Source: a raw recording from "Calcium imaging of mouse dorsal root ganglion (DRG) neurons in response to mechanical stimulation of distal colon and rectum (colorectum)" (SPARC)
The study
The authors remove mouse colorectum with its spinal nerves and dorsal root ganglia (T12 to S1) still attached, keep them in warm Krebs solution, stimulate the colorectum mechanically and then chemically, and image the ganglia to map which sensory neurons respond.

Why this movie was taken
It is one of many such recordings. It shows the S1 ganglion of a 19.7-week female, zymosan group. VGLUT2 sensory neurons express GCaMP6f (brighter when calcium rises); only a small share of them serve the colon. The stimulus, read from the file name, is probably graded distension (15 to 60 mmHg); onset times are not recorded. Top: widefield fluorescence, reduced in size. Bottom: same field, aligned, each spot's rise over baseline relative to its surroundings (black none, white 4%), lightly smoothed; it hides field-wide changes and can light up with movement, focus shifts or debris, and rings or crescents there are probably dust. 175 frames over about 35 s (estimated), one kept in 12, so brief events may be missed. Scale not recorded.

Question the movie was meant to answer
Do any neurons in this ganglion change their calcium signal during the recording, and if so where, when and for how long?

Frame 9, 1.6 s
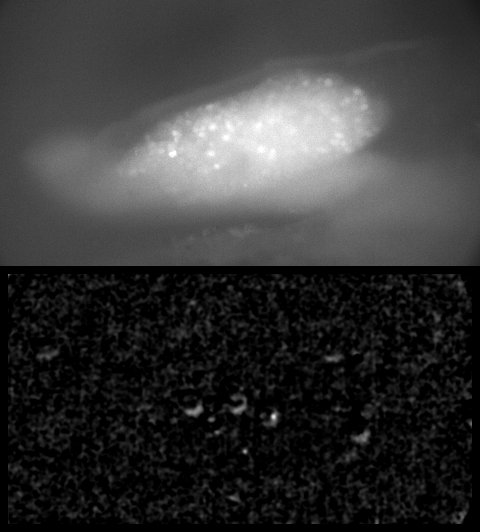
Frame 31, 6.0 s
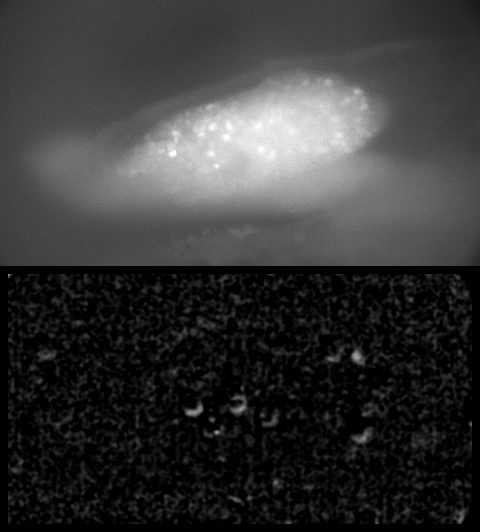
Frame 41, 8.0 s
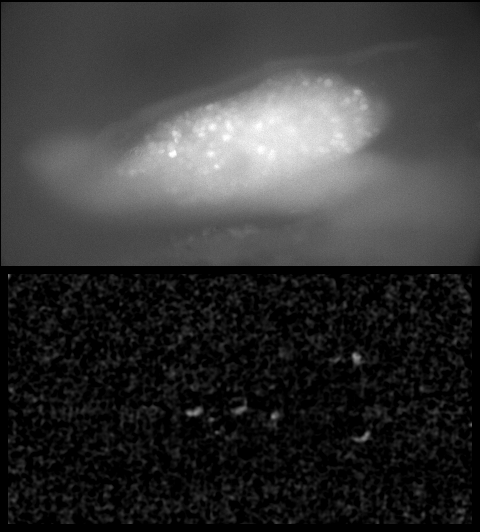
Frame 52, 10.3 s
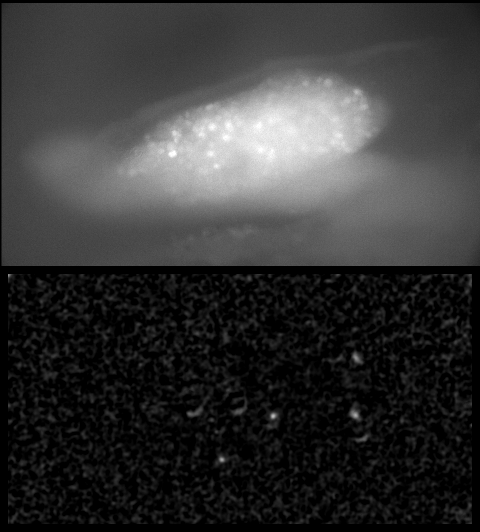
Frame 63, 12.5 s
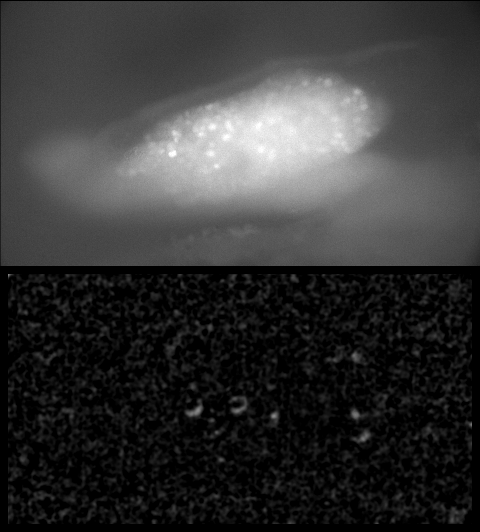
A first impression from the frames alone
One neuron switches on before any pull, after a slow ramp, and stays bright for the rest of the recording. Seen: a place darker than its own baseline brightens slowly, then jumps between 1.2 and 1.6 s. It peaks about 26% above its start near 2.4 s and still holds about 70% of that gain at 35.0 s. Neighbours, position and sharpness do not change at onset, and all four pulls pass without a clear second step. By 34 to 35 s the rise map again shows a dark disc there although the raw soma is bright, so the soma has dropped below a baseline that includes its bright state: the decline is very slow but real. Known: a burst in a sensory soma usually clears in seconds. Inference: sustained spontaneous firing (possible in an inflamed-gut group), a depolarised plateau, store release or failing calcium extrusion in a damaged cell. The ramp before the jump would suit a slow depolarisation reaching threshold.

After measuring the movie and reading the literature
Two neurons switch on and stay bright
In one mouse ganglion, 2 of 101 visible nerve cells rose to a high calcium signal before any visible tissue pull and were still bright in later-looking recordings; loss of calcium control is the likeliest reason, but whether the cells were dying or alive and active was not tested.

One of 101 visible somata in this S1 ganglion switches from nearly invisible to bright and stays so. In raw pixels it creeps up about 4% over 1.2 s, jumps between 1.2 and 1.8 s, peaks 28% above its start at 2.2 s and keeps 70% of that gain at 35 s. The early ramp is steeper than any later stretch of the same trace. Position and shape hold, neighbours barely change, and nothing is clipped. The first visible pull comes 6 s later. That much is seen.

The other recordings add two facts. The soma is dark in both Lyr1 movies and bright from the first frame of Lyr2_3s, near the level where this movie ended. In Lyr1_2d a different soma, about 194 px away, ramps for several seconds and holds; it is dim only before that moment and bright in the other three recordings. So 2 of 101 visible somata in one ganglion show the form. Their states imply a recording order, but timestamps and focal depth are unknown. None was clear in one other zymosan and one saline animal, too few to tie it to inflammation.

What it means is open. Most clear evoked signals here fall to half in one to seven seconds, and single-spike signals in this preparation clear in one to two. A state that outlasts a recording suggests failing calcium control, about 50% likely. Calcium-loaded neurons are known in cut brain tissue, and abrupt cell-by-cell loss of control in culture. Against this, and against the first reader, the soma rises with all four pulls, by 0.4 to 1.1%, the largest mean of 101 spots. That would suit a living, stretch-sensitive cell. It could also be movement: the change has a weak negative edge and a 0.1 px shift, beside dust. The second cell cannot settle it, because its plateau is clipped. Sustained firing or a depolarised plateau is therefore kept at about 35%; prolonged elevations do occur in DRG neurons after formalin.

Cause is untested: no death stain, voltage record, sodium-channel block or lamp control exists in these files, and one frame in 12 cannot show firing. The source paper, in the parts read, describes evoked responses in 12 male mice and no non-recovering cell. The nearest result opened is the slice study PMC11232372; what is left as new is catching the switching moment, ramp included, in two ganglion neurons. Its practical use is as a warning: such cells would enter variance-based lists of responders.

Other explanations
1) Living cell with sustained spontaneous firing or a depolarised plateau (zymosan inflammation possible but untested): about 35%. For: ramp then jump suits threshold crossing; slow decline; pull-locked +0.4 to +1.1% in 4 of 4 pulls, growing over the first three; extra plateau fluctuation. Against: in Lyr2_3s B is no noisier than neighbours (0.0029 against 0.0016-0.0034); no on-off switching, though 5 Hz sampling cannot show tonic firing; single-spike signals clear in 1-2 s, so firing would have to continue. The pull rises may be movement: weak negative edge, 0.1 px shift. At the same site in Lyr1_2d, with the cell dark, 3 pulls gave +0.2, +0.3 and -0.1%, but a dark cell is less sensitive to movement.
2) Store release or pump/mitochondrial failure without injury: about 10%; not separable here.
3) Early step of the stimulus protocol with no visible pull: about 3%. Valve times are not recorded. Against: onset 6 s before the first pull, and A's ramp also starts several seconds before its own first pull.
4) Focus, movement, debris, splice or clipping creating B's main jump: under 2%.
Trigger, kept separate: dissection damage or excitation light could lie behind the leading explanation. Light: both switches begin within seconds of a file's start, but only 2 of 101 cells did so and no control exists.
Focal plane: B absent from Lyr1 because of focus? Neighbours have equal or similar contrast there (for example 1.19 against 1.19, and 1.21 against 1.17), and B is also dark at the start of the main movie; the depth of B itself is unknown, so this weakens only the inferred order.

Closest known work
NEAREST: PMC11232372 (opened, passages). Acute neonatal mouse cortex slices: GCaMP-filled neurons with propidium iodide-positive cells, more with incubation, not joining evoked activity. Same: lasting GCaMP brightness in excised tissue. Differs: cortex, death marker used; passages read do not show the moment of switching; and B here may respond weakly to pulls.
PMC9313431 (opened, passages): cultured cortical neurons under glutamate lose calcium control at random times; one did so before glutamate and three reversed. Same: cell-by-cell persistent rise. Differs: toxin, dye, culture.
PMC6625980 (opened, passages and Results section): formalin gives prolonged calcium elevation in 138 of 177 activated DRG neurons in awake mice. Same: DRG soma, prolonged, living. Differs: irritant, many cells, no lone unstimulated switch.
PMC11017743 (opened, passages): spontaneous DRG transients in inflammation, below 1 Hz, lidocaine-sensitive. Differs: transients.
PMC6529466 (opened, passages): spontaneous DRG activity after axotomy; no matching plateau in passages returned.
PMC6513768 (opened, passages): same kind of preparation; GCaMP6f back to baseline in 1-2 s. This is the contrast.
LEFT AS NEW: the switching moment itself, with a ramp, in 2 of 101 DRG somata of one excised ganglion.

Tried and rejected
Rejected as the source of the main jump: focus, drift, debris, duplicates, clipping, lamp-on jump. Projection, averaging and excerpting: the jump is in the unsmoothed top panel in single frames; that panel is reduced in size and aligned, which cannot make one soma jump 28%. Keeping 1 frame in 12 could hide fast steps or firing and makes ramp shape coarse; the ramp's start is cut off. Only the lower panel's dark disc is a processing product.
My own first claim of no clear stretch response was wrong as stated and is withdrawn. My first distance between A and B (184 px) was wrong: it is about 194 px from the coordinates.
Small late 'persistent' hits in the saline movie mostly start together at 27.4 s, at the end of the last pull, and many hits in Lyr2_3s lie in dim background; none exceeds the >10% rise that A and B show. One zymosan L1 cell held for about 7 s to half, slower than most but it recovered. The detector finds known decaying responses, so its empty result in the other animals counts, but only for 2 animals.
Soma/ring ratios between movies were not compared directly because contrast differs; a tissue intensity map was used, residual about 1 unit. Blank Lyr1 plots were an axis limit; printed numbers were used.

